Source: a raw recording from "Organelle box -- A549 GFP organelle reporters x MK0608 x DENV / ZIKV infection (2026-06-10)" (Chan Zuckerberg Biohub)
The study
Live A549 human lung adenocarcinoma cells carrying one GFP organelle marker and one mCherry virus reporter are filmed with or without dengue or Zika virus, and with MK-0608 (an inhibitor of viral genome replication) or its solvent DMSO.

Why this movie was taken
It is one field of well 02, uninfected with DMSO, the no-virus vehicle control for this marker; nine fields were filmed, and they may overlap. Top left: GFP-G3BP1, a stress granule marker (maximum projection, perhaps not the cells' full depth). Top right: label-free phase, one plane. Bottom left: mCherry pAL17, a ZIKV translocation sensor; from general knowledge, such sensors sit in the endoplasmic reticulum and enter the nucleus when cut by viral protease. Bottom right: merge, GFP green, mCherry magenta. Spinning-disk confocal, 0.352 µm per pixel, gamma 0.7, fixed contrast; bright parts can saturate. Only four frames, at 0, 6, 12 and 18 h after the first, so events between frames are unseen. No bleaching, drift or focus correction was added. How the mCherry planes were combined is not stated.

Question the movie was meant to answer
Without virus or inhibitor, how are G3BP1 and the sensor distributed in the cells, and do they or the cells change over 18 h?

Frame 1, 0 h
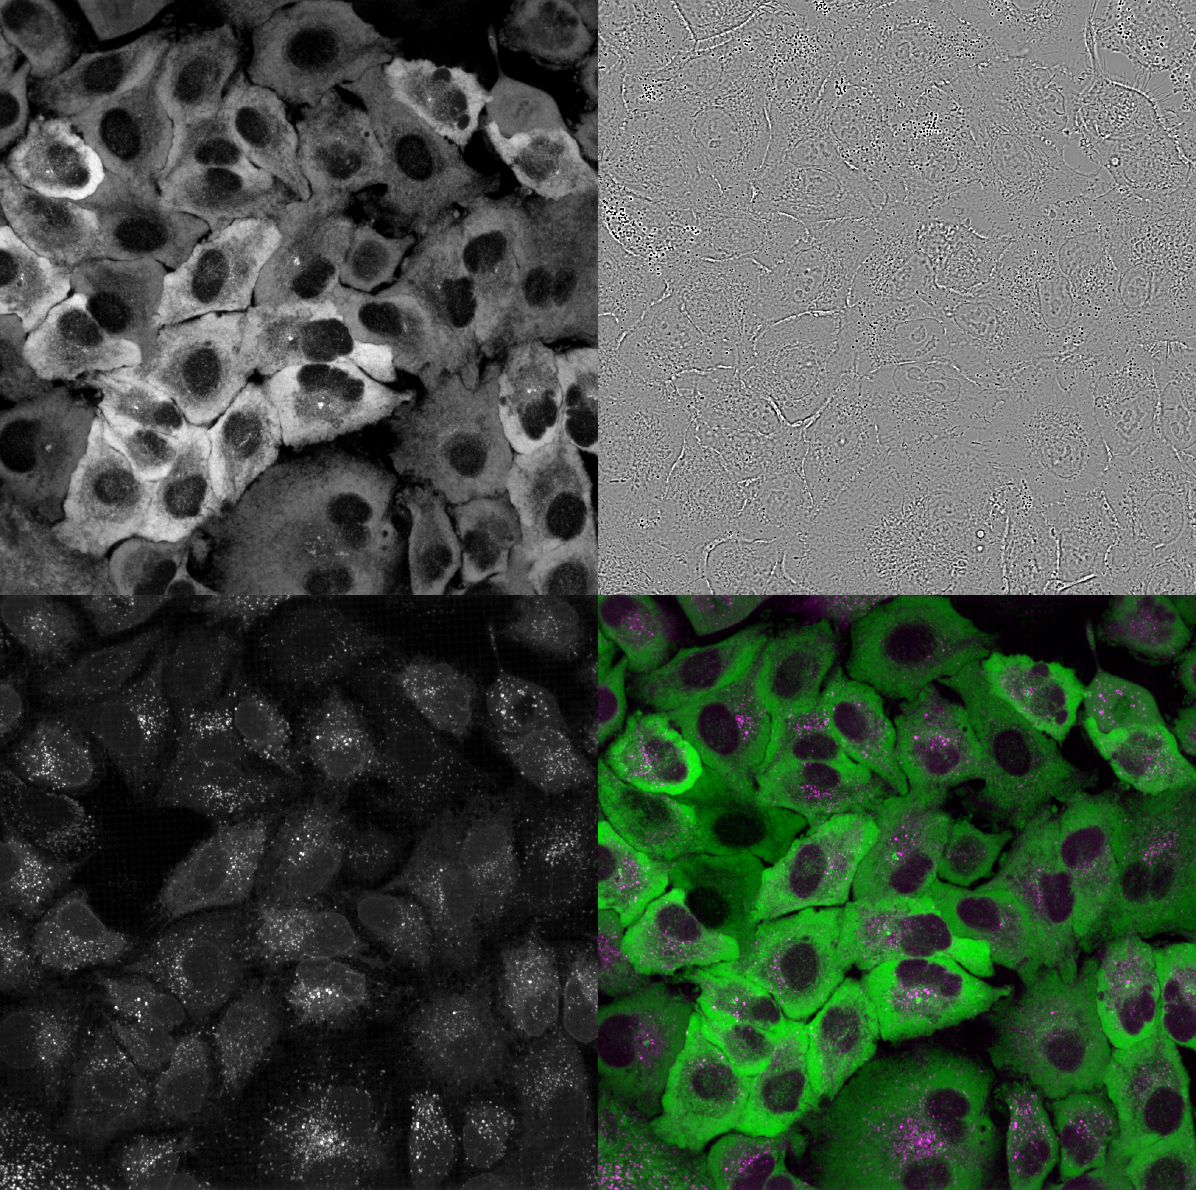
These A549 cells are unstressed at the start, with their G3BP1 almost entirely dispersed. G3BP1 is a cytoplasmic RNA-binding protein; in other work it condenses untranslating mRNA into stress granules (PMC10830107). Here GFP-G3BP1 fills the cytoplasm smoothly and is largely excluded from interphase nuclei. Its level differs severalfold between neighbours, probably from uneven transgene expression. Some cells hold one or several small bright spots beside the nucleus, too sparse for a typical stress response. The brightest lie in the same perinuclear zone as sensor puncta but coincide with them no more often than chance, which argues against simple signal overlap; their identity is unknown.

The pAL17 sensor should stay tethered outside the nucleus unless viral protease cuts it, and no virus is present. It appears mostly as perinuclear puncta over a weak haze that also rims some nuclei, as an ER pool continuous with the nuclear envelope would. The puncta are probably endolysosomes, where mCherry resists acid quenching (PMC3931630). Many nuclei carry faint sensor signal, mostly weaker than the cytoplasm beside them, setting a background without protease, while two adjacent cells show almost none.

The cells form a nearly confluent, spread layer, with roughly 50 in view and one larger opening near the upper edge. The culture is already dividing: beside that opening one cell lacks a dark nucleus, G3BP1 filling it around a small tangle of chromosomes while sensor puncta stay outside, as after nuclear envelope breakdown. Several other cells have lobed or multiple nuclei, including one giant cell, so these shapes exist without infection. The later frames test whether DMSO, crowding and time alone alter this baseline.

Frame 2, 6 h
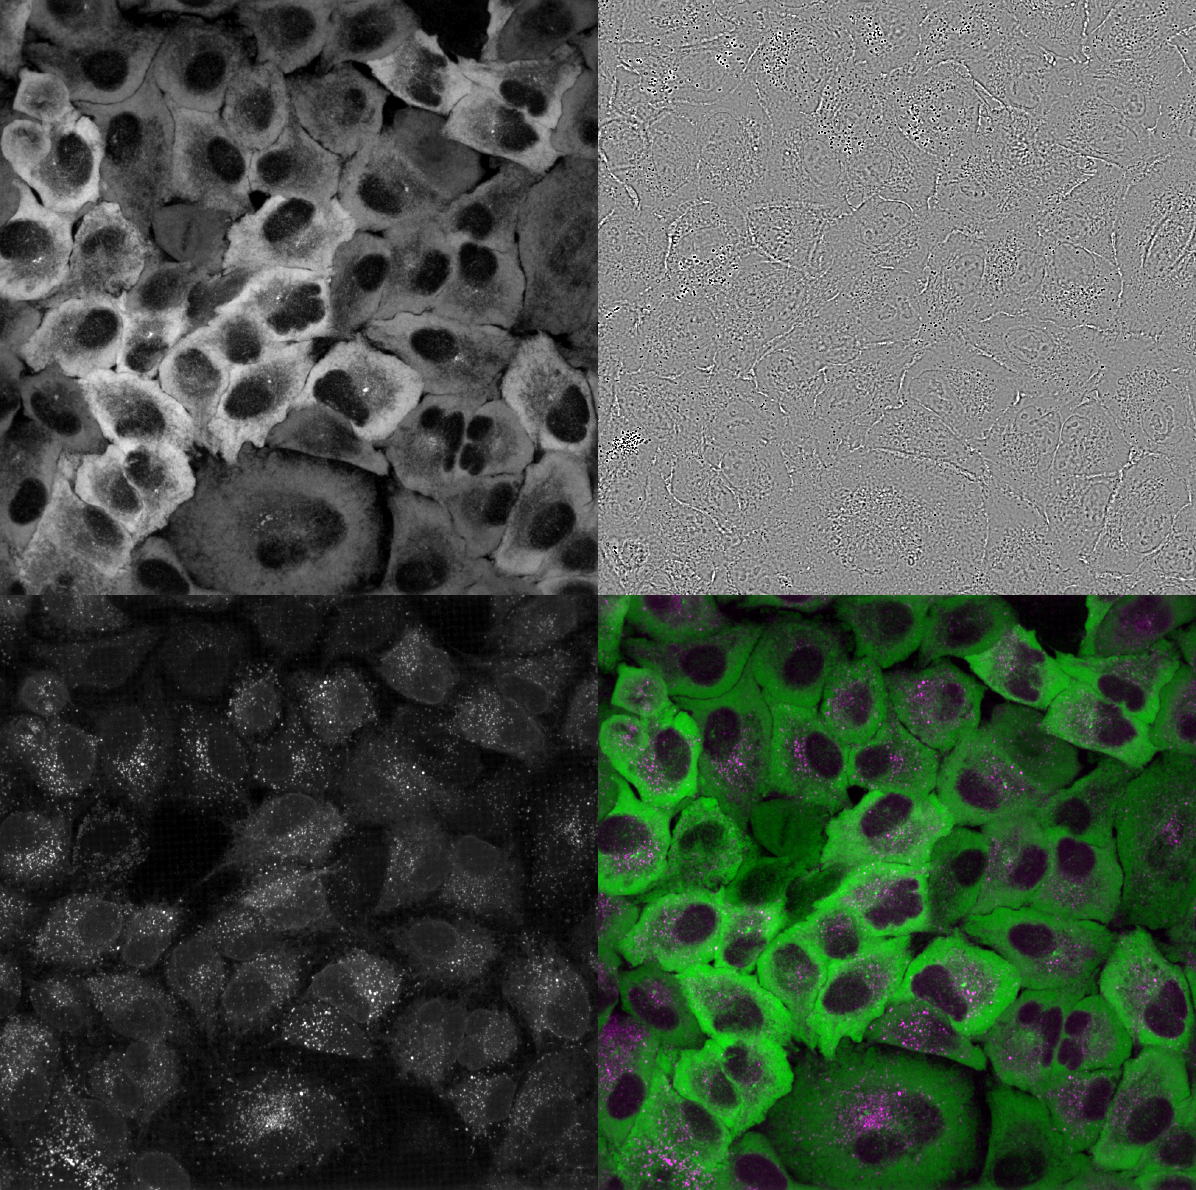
The cells stay unstressed but are far from static: over 6 h they migrate, exchange neighbours and divide, and the cell-free area halves, from about 8% to 4% of the field. Roughly 60 cells are now in view, up from about 50. A weakly expressing, nearly sensor-negative cell has lost its dark nuclear outline, and G3BP1 now fills it evenly around a thin dark band. This fits metaphase, when the nuclear envelope has broken down and aligned chromosomes exclude the protein. Near one edge of the field, two small rounded cells sit side by side, about 15 µm apart, each with G3BP1 spread around a small crumpled dark patch; they look like newborn daughters whose condensed chromatin has not yet become a clear nucleus. Two flat cells with mirror-image lobed nuclei lie side by side lower in the layer. Each has its own cluster of sensor puncta on its outer side, which favours recent daughters over one multinucleate cell, though the division itself was not seen.

G3BP1 elsewhere remains dispersed, with the same sparse perinuclear spots, so neither DMSO nor crowding has induced a granule response at this time point; brief granules between frames would be missed. The sensor remains in perinuclear puncta with only faint nuclear signal, as expected without viral protease. A mitotic cell could mix sensor and nuclear contents without cleavage.

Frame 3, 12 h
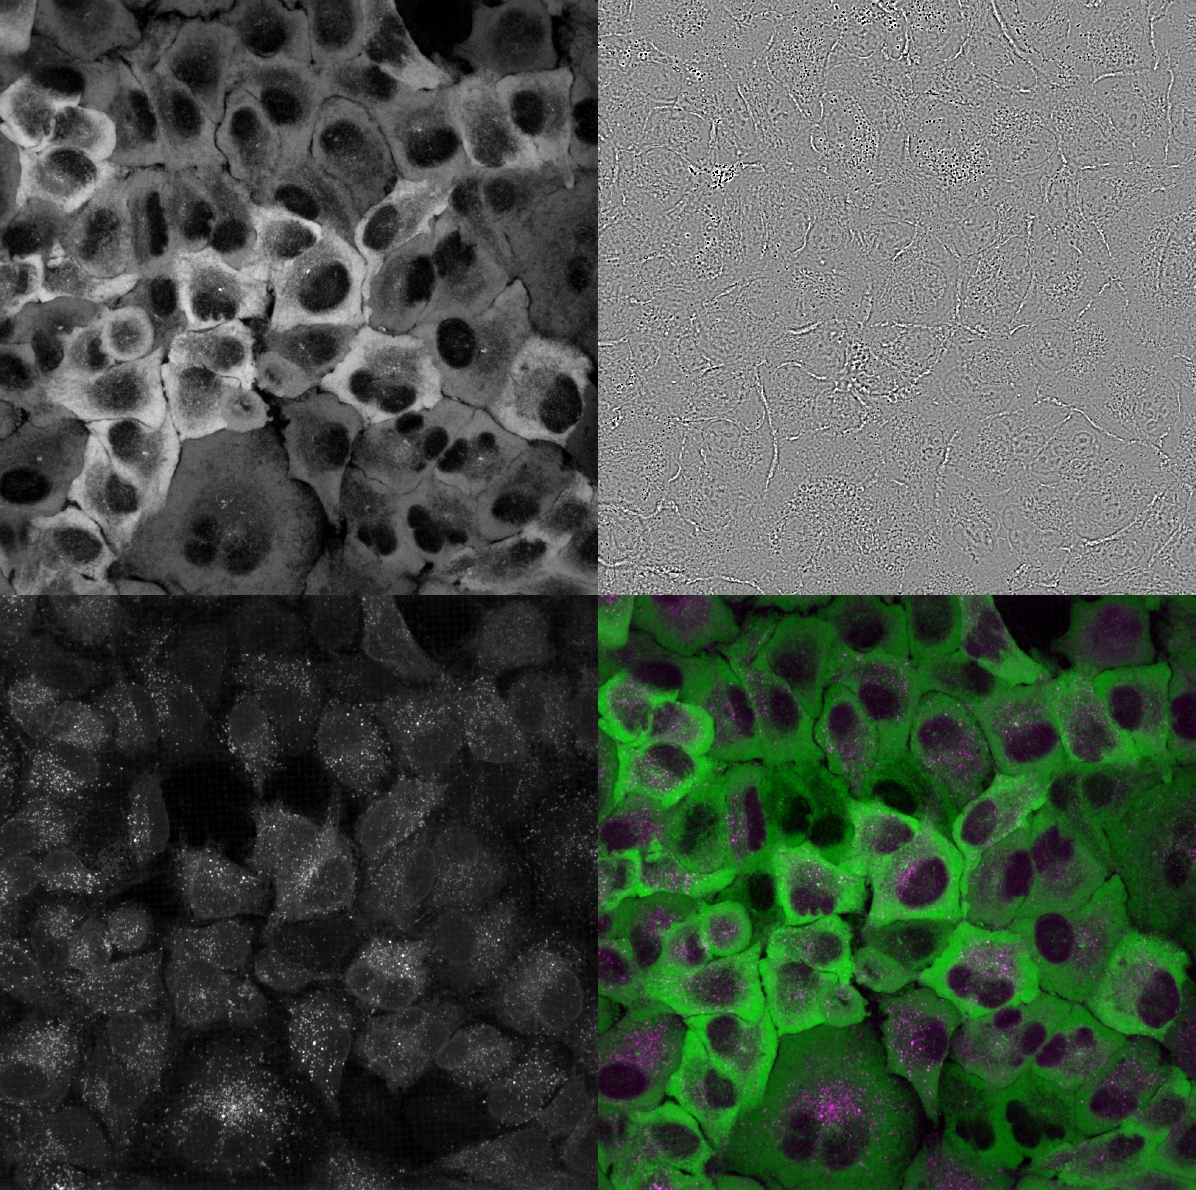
Division keeps adding cells: roughly 68 are in view, up from about 60, while the remaining cell-free area stays near 4%. The weakly expressing cell suspected of being in metaphase has probably completed division. In about the same place, two adjacent nuclei now exclude G3BP1 again, within a region that still lacks sensor signal. This fits rebuilt nuclear envelopes in two daughters, although anaphase was missed. The mirror-image lobed nuclei have spread into two groups, again favouring separating daughters over one multinucleate cell. Below them, another sensor-poor area that held one nucleus now has two clusters of lobed nuclei, perhaps from uneven chromosome segregation, but cells could have migrated in.

A newer division shows next to the giant cell. Two small rounded cells about 18 µm apart each hold G3BP1 throughout, around a small crumpled dark patch, with their sensor puncta gathered nearby. They look like daughters just past telophase, whose nuclei have not yet cleared G3BP1. A different, strongly expressing round cell has a hazy central nucleus and presses against a neighbour's crescent-shaped one. It may sit on top or be engulfed; a projection cannot distinguish these.

G3BP1 stays dispersed with only sparse perinuclear spots, so division and crowding have not triggered a visible stress granule response. The sensor remains in perinuclear puncta, still densest at the giant cell's centre, without clear nuclear accumulation.

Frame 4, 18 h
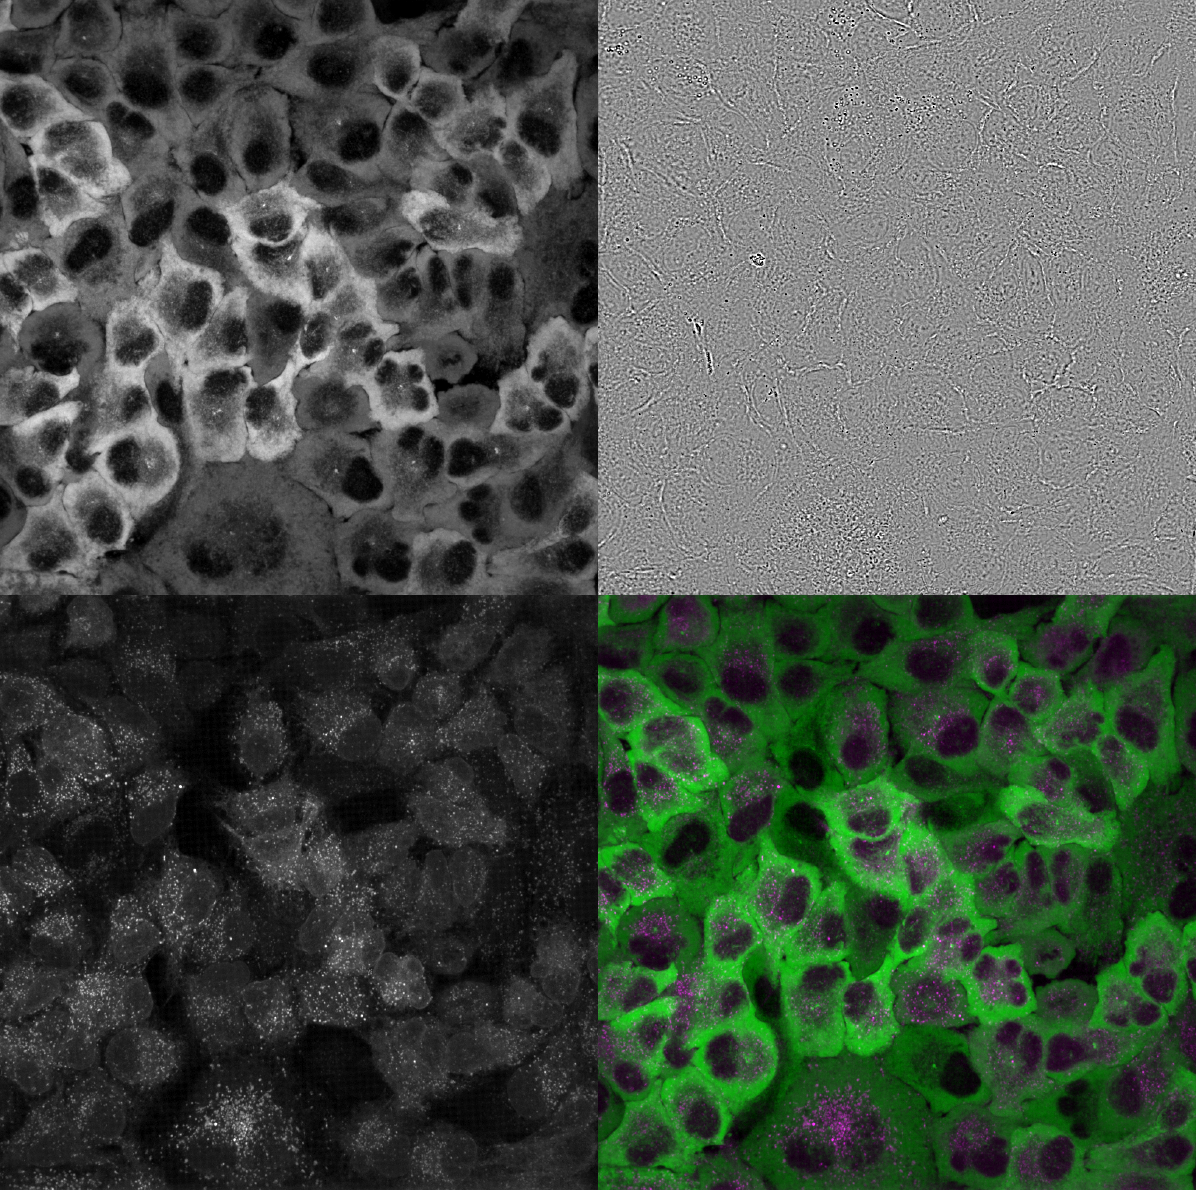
The layer keeps growing and compacting without visible stress. Roughly 83 A549 cells are in view, up from about 68, packed closer and smaller, and the G3BP1-free space at the upper edge has shrunk to about a third of its earlier area, probably through division and migration. The two likely daughters of the suspected mitotic cell seem to have parted, as two smooth nuclei now sit in nearby sensor-poor cytoplasm, though other sensor-poor cells nearby leave their identity uncertain. Two narrow, parallel nuclei elsewhere could be new daughters, but migration could have paired them.

Division continues in the crowded layer. Two small, weakly expressing neighbours about 17 µm apart each have G3BP1 around a thin, crumpled dark patch instead of a sharp nucleus, which fits daughters just past telophase. Another weakly expressing cell with a blurred nucleus may simply lie over or under a neighbour, as the projection blends layers. One strongly expressing cell has several nuclear lobes and no virus to explain them; micronucleation after faulty division is possible.

G3BP1 remains dispersed with sparse spots, no more numerous than at the start. The sensor remains mostly in puncta, densest in the giant cell, and nuclei still carry about four fifths of the signal of the cytoplasm beside them, the same as at 0 h. At these four sampled times, then, time, crowding and DMSO cause neither widespread stress granules nor apparent sensor activation, though overlapping cells and lobed nuclei complicate scoring.

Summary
In these uninfected A549 cells, GFP-G3BP1 acts as a reserve: in other work it condenses untranslating mRNA into stress granules (PMC10830107), but here it stays dispersed in the cytoplasm from 0 to 18 h. Without viral protease, the pAL17 sensor should remain outside the nucleus. It appears mainly as perinuclear puncta, probably endolysosomal, over a weak haze that rims some nuclei, with faint signal over many nuclei from the start.

The cells keep dividing. At 0 h the layer is nearly confluent, with about 50 cells in view, one of them in mitosis, and some lobed or multiple nuclei. By 6 h the cells have moved and the cell-free area has halved; one sensor-poor cell looks like metaphase and a rounded pair looks like newborn daughters. At 12 h two nuclei lie near the metaphase cell's former place, as expected after division, and another newborn pair appears. By 18 h about 83 smaller, tightly packed cells fill the same field, again with a newborn pair, through division and perhaps migration. The giant cell persists in all four frames, and its sensor puncta stay clustered near its nuclei. No clear cell death is seen.

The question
The movie answers this largely, at four time points. All four frames show G3BP1 dispersed and mostly excluded from interphase nuclei, with only sparse perinuclear spots, and the sensor mainly in puncta. Nuclei carry about 0.8 times the sensor signal of the cytoplasm beside them at every time. Neither distribution changes clearly, whereas the cells do: they rearrange by 6 h, divide throughout, and are most crowded at 18 h.

Both reporters can respond in this experiment. In one field of a Zika-infected DMSO well, bright G3BP1 granules had become widespread by 12 h and the sensor filled many nuclei, so the quiet pattern here is informative. An uninfected MK-0608 field stays quiet too.

Granules that formed and dissolved between frames would be missed. Faint nuclear sensor signal may come from cytoplasm above or below, and crowding makes this worse at 12 and 18 h. Possible bleaching and focus drift prevent firm claims about intensity. Without an untreated well, DMSO's own effect cannot be isolated.

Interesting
1. Lobed or multiple nuclei occur in all frames, including the giant cell and a strongly expressing cell at 18 h. Faulty division or failed cytokinesis could produce them. Their presence is fairly certain, their origin is not. Filming a DNA dye every few minutes, in parental cells too, would test this and any reporter effect.

2. Sensor-poor cells persist as patches, often with weak G3BP1. They may be clones that lost or silenced the transgenes and so could not report infection. I am confident of the low signal, less so of inheritance. Lineage tracking, sorting and transgene PCR would test it.

3. At 12 h a strongly expressing round cell lies against a neighbour's crescent-shaped nucleus, and another ring-like arrangement appears at 18 h. Unlike the newborn pairs, these are not explained by division alone. Cell-in-cell engulfment is possible, but simple overlap is as likely. Full-depth stacks with a membrane dye and a marker of the vacuole around an engulfed cell would separate them.

